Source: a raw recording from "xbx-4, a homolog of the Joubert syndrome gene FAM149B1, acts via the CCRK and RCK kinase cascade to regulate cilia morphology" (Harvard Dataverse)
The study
The authors film GFP-tagged XBX-4 in sensory cilia of live worms, wild type or dyf-18 mutant (DYF-18 is the worm CCRK kinase), in amphid, phasmid and AWA neurons, to make kymographs and measure particle velocities.

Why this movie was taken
It is one of several phasmid recordings in the dyf-18 mutant. The deposit includes recordings used for kymographs and others filed as not moving or discarded, so movement should not be assumed. The field is a live tail; grey is XBX-4::GFP, expressed from the xbx-4 promoter (promoter and tag order inferred from the file name). Dendrites and tissue autofluorescence may also appear. Single plane, one channel (488 nm), 512 x 512 px at 0.133 µm per pixel, 429 frames about 0.301 s apart, 0 to 128.7 s. No stimulus is recorded; age, immobilisation and body orientation are unknown. Light smoothing, fixed contrast with gamma 0.5 (brightest spots may clip), no bleach correction. Probably motion-aligned before deposit, so shifting black borders and whole-image jumps or rotations can be artefacts. Out-of-plane events cannot be followed.

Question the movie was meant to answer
Where is XBX-4::GFP in phasmid cilia of a dyf-18 mutant, and do any particles move along them, in which direction and how fast?

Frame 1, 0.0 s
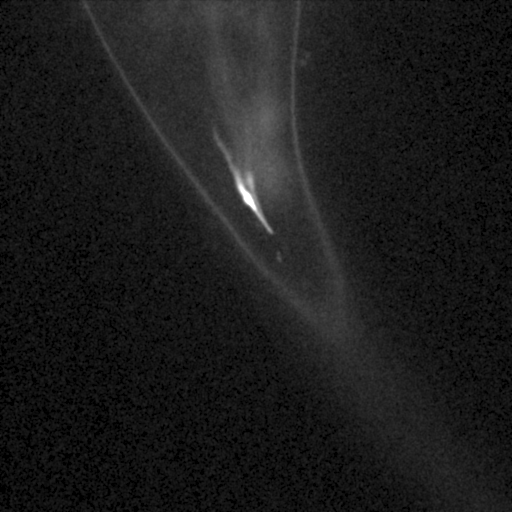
Two ciliated neurons, PHA and PHB, sit on each side of the worm's tail. Each sends a dendrite posteriorly that ends in a single cilium, and the pair share a channel, formed by glia, that opens through the cuticle. Cilia make no protein, so intraflagellar transport (IFT) builds and supplies them: kinesin-II and OSM-3 carry trains from base to tip, and dynein returns them. In other studies, DYF-18 and the related kinase DYF-5 restrain cilium length and help regulate these motors. The recording asks where XBX-4, a candidate ciliary regulator, resides without DYF-18, and whether it travels like IFT cargo.

XBX-4::GFP is strongly concentrated at one ciliary ending. A faint process, probably the dendrite, enters from the anterior and leads into an intense, swollen stretch about 4 µm long, then a thinner strand of similar length pointing toward the tail tip. The swelling probably spans the ciliary base and proximal cilium, but its clipped signal hides the boundary between them. It could reflect protein build-up, or overlapping cilia. A dimmer neighbouring process converges on it, probably the partner cilium. Diffuse tissue signal is probably autofluorescence. One frame cannot show transport, and without a wild-type comparison the swelling cannot be attributed to losing DYF-18.

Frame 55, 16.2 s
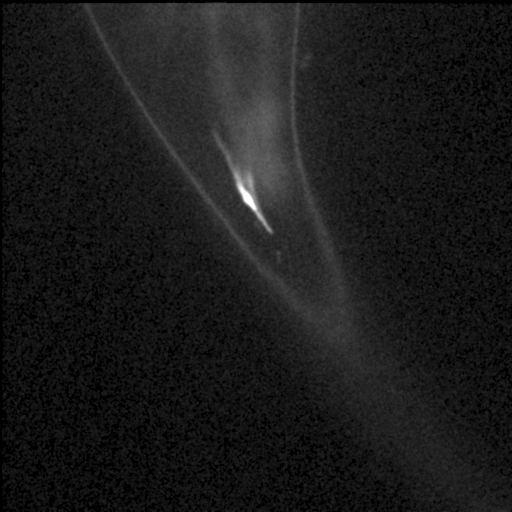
XBX-4::GFP keeps essentially the same distribution over these 16 s. It stays concentrated in the swollen stretch at the probable ciliary base and proximal cilium, the thinner strand still ends at the same place, and no discrete particle can be followed along it. The reservoir is therefore stable on this timescale, either because XBX-4 is held there or because arrivals and departures balance.

That does not exclude transport. In other C. elegans studies, IFT trains move at roughly 0.5 to 1.2 µm/s along the shaft, so one would cross this roughly 4 µm strand in about 3 to 8 s, long enough to appear in ten or more successive frames. Regular trains carrying about a fifth of the strand's signal would therefore have stood out, but fainter or occasional ones could be lost in its fluctuations. Clipping would also hide modest exchange within the swelling, where phasmid kinesin-II is known to move slowest, at about 0.1 to 0.35 µm/s across the transition zone (PMC11043347). The neighbouring process has lost nearly a fifth of its signal and the dendrite about a tenth, while the strand has not dimmed. Bleaching with a small focus change explains that more readily than protein leaving the cilium.

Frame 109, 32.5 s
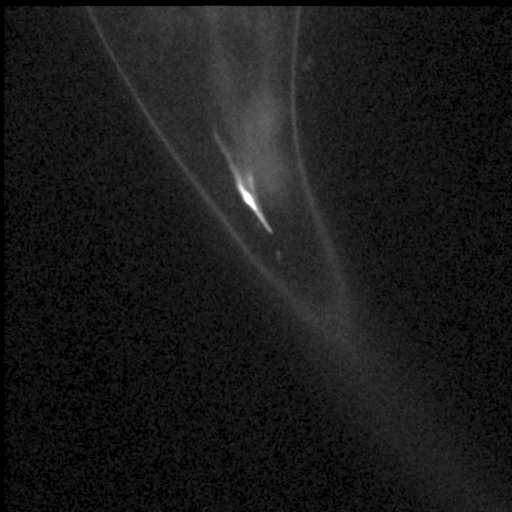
XBX-4::GFP remains concentrated at the probable ciliary base and proximal cilium, with no net shift toward the tip. After 32 s the thinner strand ends within about 0.1 µm of where it did and is about as bright, so the cilium shows no sign of lengthening, shortening or filling with XBX-4. No particle can be followed along it from frame to frame, though faint IFT-like movement could still be missed.

The visible difference is upstream: the clipped stretch has retreated by about 0.5 µm at its anterior end, and the neighbouring process is about a third dimmer. Bleaching alone should also dim the strand, so a slight tilt or focus change probably offsets it there, although local loss of XBX-4 cannot be excluded. A faint double spot about 3 µm beyond the strand stays put, so it does not behave like a moving train. It lies about 1 µm to one side of a much fainter, thin curved line, readable only when successive frames are combined, that runs from just beyond the strand toward the tail tip. That line is the better candidate for a distal piece of cilium, so the strand's visible end may not be the true ciliary tip.

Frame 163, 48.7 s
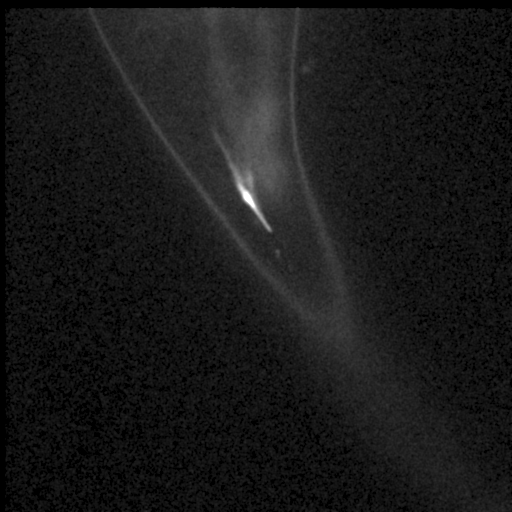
XBX-4::GFP stays concentrated at the probable ciliary base and proximal cilium, and the cilium shows no net growth or redistribution of protein over these 16 s. The strand's end and the spot beyond it jump together by up to about 0.3 µm between successive frames and back again, which is tail movement or imperfect alignment, not a change in ciliary length. No discrete particle can be followed toward or away from the tip.

Fading upstream continues smoothly: the dendrite has lost about 30% of its starting signal and the partner process about 40%, and the clipped part of the swelling keeps shrinking from its anterior end. The strand, whose signal is not clipped, has barely dimmed. Bleaching alone would not spare one stretch of the same cilium; in another dyf-18 recording from this set, strand and base fade together. Bleaching combined with a focus or tilt change that favours the strand therefore explains this best, although local loss of XBX-4 upstream remains possible. A largely retained pool, with slow or balanced exchange, still fits, but faint IFT movement cannot be excluded.

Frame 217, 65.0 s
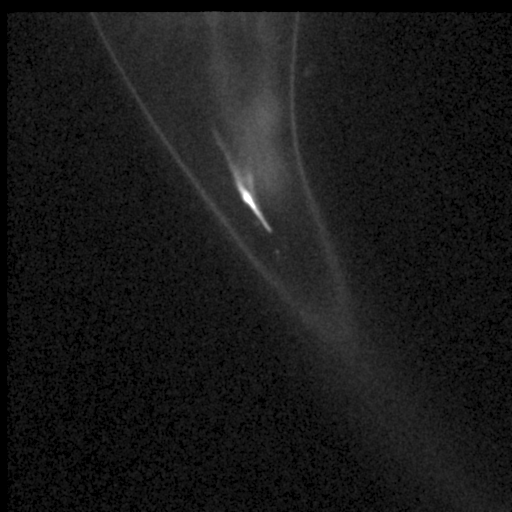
The cilium maintains its XBX-4::GFP distribution for another 16 s, with most protein at the probable base and proximal region and a dimmer, stable supply in the strand. Halfway through the recording, the strand shows no progressive build-up at its end. A sustained, sizeable imbalance between delivery and return should shift protein along the cilium, so retention or balanced exchange remains likelier.

The strand looks brighter just beyond the swelling for a moment, but the gain is gone when neighbouring frames are combined and the strand is no wider there. It is a brief fluctuation and gives no evidence of a slow or stalled IFT train. The anterior shoulder of the swelling has dimmed to about 40% of its starting signal while the distal strand has barely changed. The spot beyond the strand is losing its more distal half, yet its distance from the strand's end stays close to 3 µm. Bleaching combined with tilt or a focus change explains this more readily than directed XBX-4 movement.

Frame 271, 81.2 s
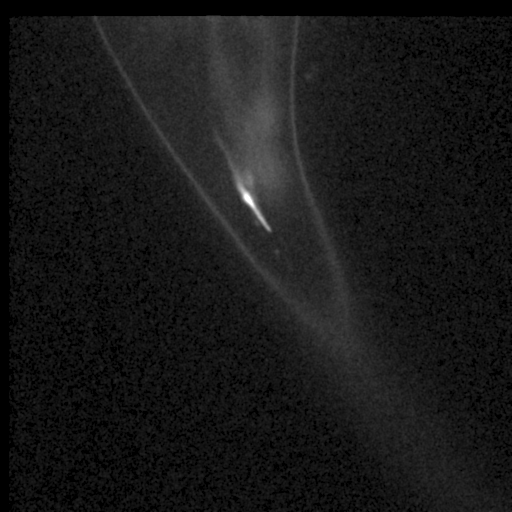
The cilium still holds its XBX-4::GFP pool in place: the probable base and proximal region remain brightest, and no protein has built up at the strand's end over 81 s. No particle can be followed in either direction, so retention or balanced exchange still fits best. Brief or faint IFT runs remain possible.

The strand's end has crept about 0.3 µm toward the head since the start. The spot beyond it has moved by the same amount, while the dendrite and nearby tissue have moved less, so the distal tail is probably tilting slightly and the cilium need not have shortened. The partner process and the dendrite leading into the swelling have fallen to about half or less of their starting signal, while the strand has kept its own. Fine structures near the strand, including a small spot beside its distal half and the thin line beyond its end, have become clearer despite bleaching. The focal plane is therefore probably moving toward these distal structures, although local exchange of XBX-4 cannot be excluded. Whether this stability depends on losing DYF-18 requires a systematic comparison with wild-type recordings.

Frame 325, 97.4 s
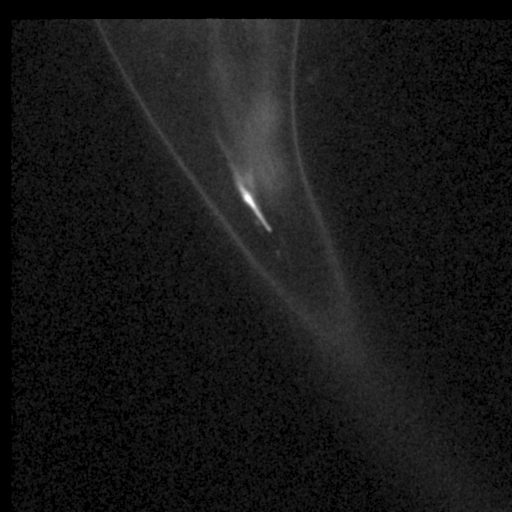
The cilium still keeps most of its XBX-4::GFP at the probable base and proximal region, and its strand shows no lengthening over 97 s. Its small apparent retreat toward the head is shared by the spot beyond it, so it is probably tilt. No particle can be followed along the strand in either direction, so retention or balanced exchange remains the best reading. Regular trains carrying about a fifth of the strand's signal would probably have stood out, but faint or brief IFT runs could still be missed.

The strand's far end looks slightly rounder and brighter than the stretch just behind it. The difference is no larger than the end's ordinary fluctuation of about 10% from frame to frame, and the strand's width has not changed. Delivery that outpaced dynein-driven return could leave a small pool at the tip, but no protein is seen travelling there and no lasting accumulation is shown. The tail cuticle has also softened, so a small focus or tilt change is at least as likely. A real tip pool should persist or grow, whereas a focus effect should come and go.

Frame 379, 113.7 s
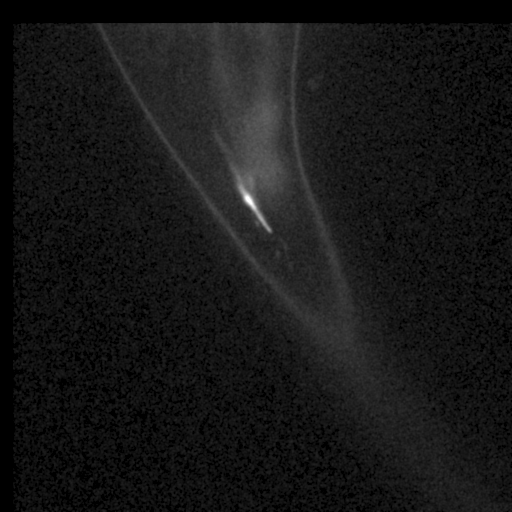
The cilium still keeps its XBX-4::GFP mainly at the probable base and proximal region, and the strand shows no growth or trackable particle in either direction. Its far end now tapers evenly. The earlier rounded look was within frame-to-frame fluctuation, so neither shape tells us whether a small tip pool formed or dispersed.

The clearer finding lies beyond the strand. A thin, curved line about 5 µm long begins roughly 1 µm past the strand's end and runs toward the tail tip, carrying only a few per cent of the strand's signal. It has sharpened although the worm is bleaching, which supports a focus shift toward it. It could be the cilium's distal segment, sparsely labelled with XBX-4, because in a wild-type recording from this set the strand continues into a similarly thin, bent, dim extension. It could also be the partner cilium or autofluorescence along the glial channel. The double spot lies about 1 µm beside this line and so is probably not part of it. A second small spot about 1 µm beside the strand's distal half has brightened without travelling, so it is unlikely to be a train that left the cilium. Retention or balanced exchange remains likeliest.

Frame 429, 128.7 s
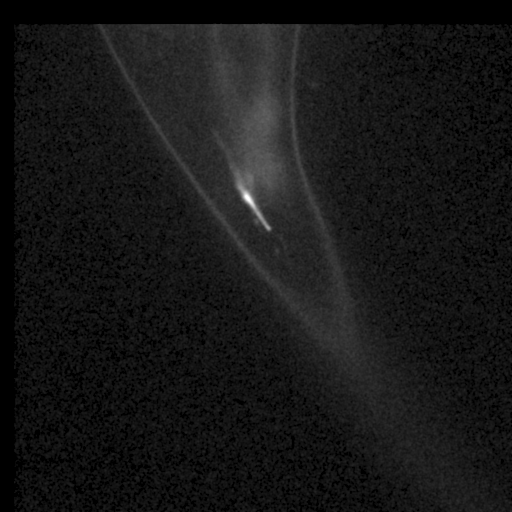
The cilium ends the recording with XBX-4::GFP still densest at the probable base and proximal region and dimmer along the strand. Swelling, strand end and side spot look displaced toward the head in the last frame, but the tail jumps by up to about 0.3 µm between successive frames and shows no net shift over this interval. This is tail movement or residual alignment error rather than ciliary shortening or transport.

Within the strand, the balance does change. Its proximal part falls from about 80% to 65% of the starting signal, and its middle drops by roughly a fifth over the last several seconds, while the end holds or brightens slightly and looks blunter. The side spot and the thin line beyond the strand also stay clear despite bleaching, so a further focus or tilt change toward the distal end is likelier than XBX-4 collecting at the tip. A brief accumulation cannot be excluded, because the recording stops there.

Over 129 s, no XBX-4 particle could be followed at 0.3 s steps, so neither direction nor speed can be assigned. Most of the visible protein is probably retained or exchanged in balance. Regular trains carrying a fifth of the strand's signal should have been seen; fainter cargo could still be hidden within that pool. A systematic comparison with wild type is needed to judge DYF-18's role.

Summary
The paired phasmid neurons PHA and PHB each extend a dendrite that ends in a cilium. Cilia cannot make protein, so motor-driven IFT supplies them; in other studies, DYF-18 acts with DYF-5 to restrain cilium length, partly through IFT (PMC9391949).

At 0 s, XBX-4::GFP fills a swollen stretch, probably the ciliary base and proximal cilium, and a dimmer strand of about 4 µm. A fainter neighbouring process, probably the partner cilium, converges on it. This pattern persists to 128.7 s without a trackable particle or steadily growing tip pool, so XBX-4 is either retained or exchanged in balance.

The dendrite falls to about 40% of its starting signal and the neighbour to about a quarter, while the middle of the strand holds near 100% until about 120 s. In another dyf-18 recording, base and strand fade together to about a quarter over the same time. Bleaching must therefore be offset in this strand, probably by a focus or tilt change, since dim structures beside and beyond it become clearer. The strand's end drifts about 0.3 µm toward the head, mostly by 81 s. The spot beyond it drifts equally and proximal tissue less, so tilt is likelier than ciliary shortening. The rounded end at 97.4 s was within normal fluctuation; the blunter end at 128.7 s comes with dimming of the middle strand and probably reflects focus.

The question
The movie answers this partly. XBX-4::GFP lies mainly at the probable ciliary base and proximal cilium, with less in the strand and dendrite; 0 s shows the dendrite and partner best, and later frames show the structures around the strand best. Two wild-type recordings also look brightest at the base, so this pattern is not unique to the mutant. Without a base or transition-zone marker, the exact compartment is uncertain.

Followed through every frame, the strand shows no sustained track in either direction and no significant bias toward base or tip, so I assign no direction or speed. Regular trains carrying about a fifth of the strand's signal would have been obvious, so large, frequent XBX-4 trains are unlikely here. Fainter or rarer cargo, and any movement inside the clipped swelling, remain possible. One worm cannot show an effect of DYF-18.

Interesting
1. The strand ends sharply, yet a thin, curved line about 5 µm long begins roughly 1 µm beyond it. It is detectable from the first seconds and clearest after about 100 s. XBX-4 may drop steeply at the boundary between middle and distal segments; a wild-type cilium in this set also continues into a dim, bent extension. My confidence is low to moderate, because the line may be partner cilium or autofluorescence of the channel. A spot about 3 µm beyond the strand lies beside this line, and another dyf-18 worm has one at a similar distance, so it may be an anatomical landmark. A tubulin or membrane marker and an untagged control would test both.

2. The strand keeps its signal better than the dendrite and swelling. Resupply or tighter retention in the cilium could contribute, but a focus shift is the simpler cause, because the strand of the other dyf-18 cilium bleaches like its base. Photobleaching only the strand, with unsaturated z-stacks, would measure exchange.

3. The neighbouring process is much dimmer even at 0 s. PHA and PHB may carry different amounts of XBX-4, through promoter activity or ciliary entry. My confidence is low, since depth could explain it. Cell-specific markers and three-dimensional measurements in both genotypes would separate these possibilities.

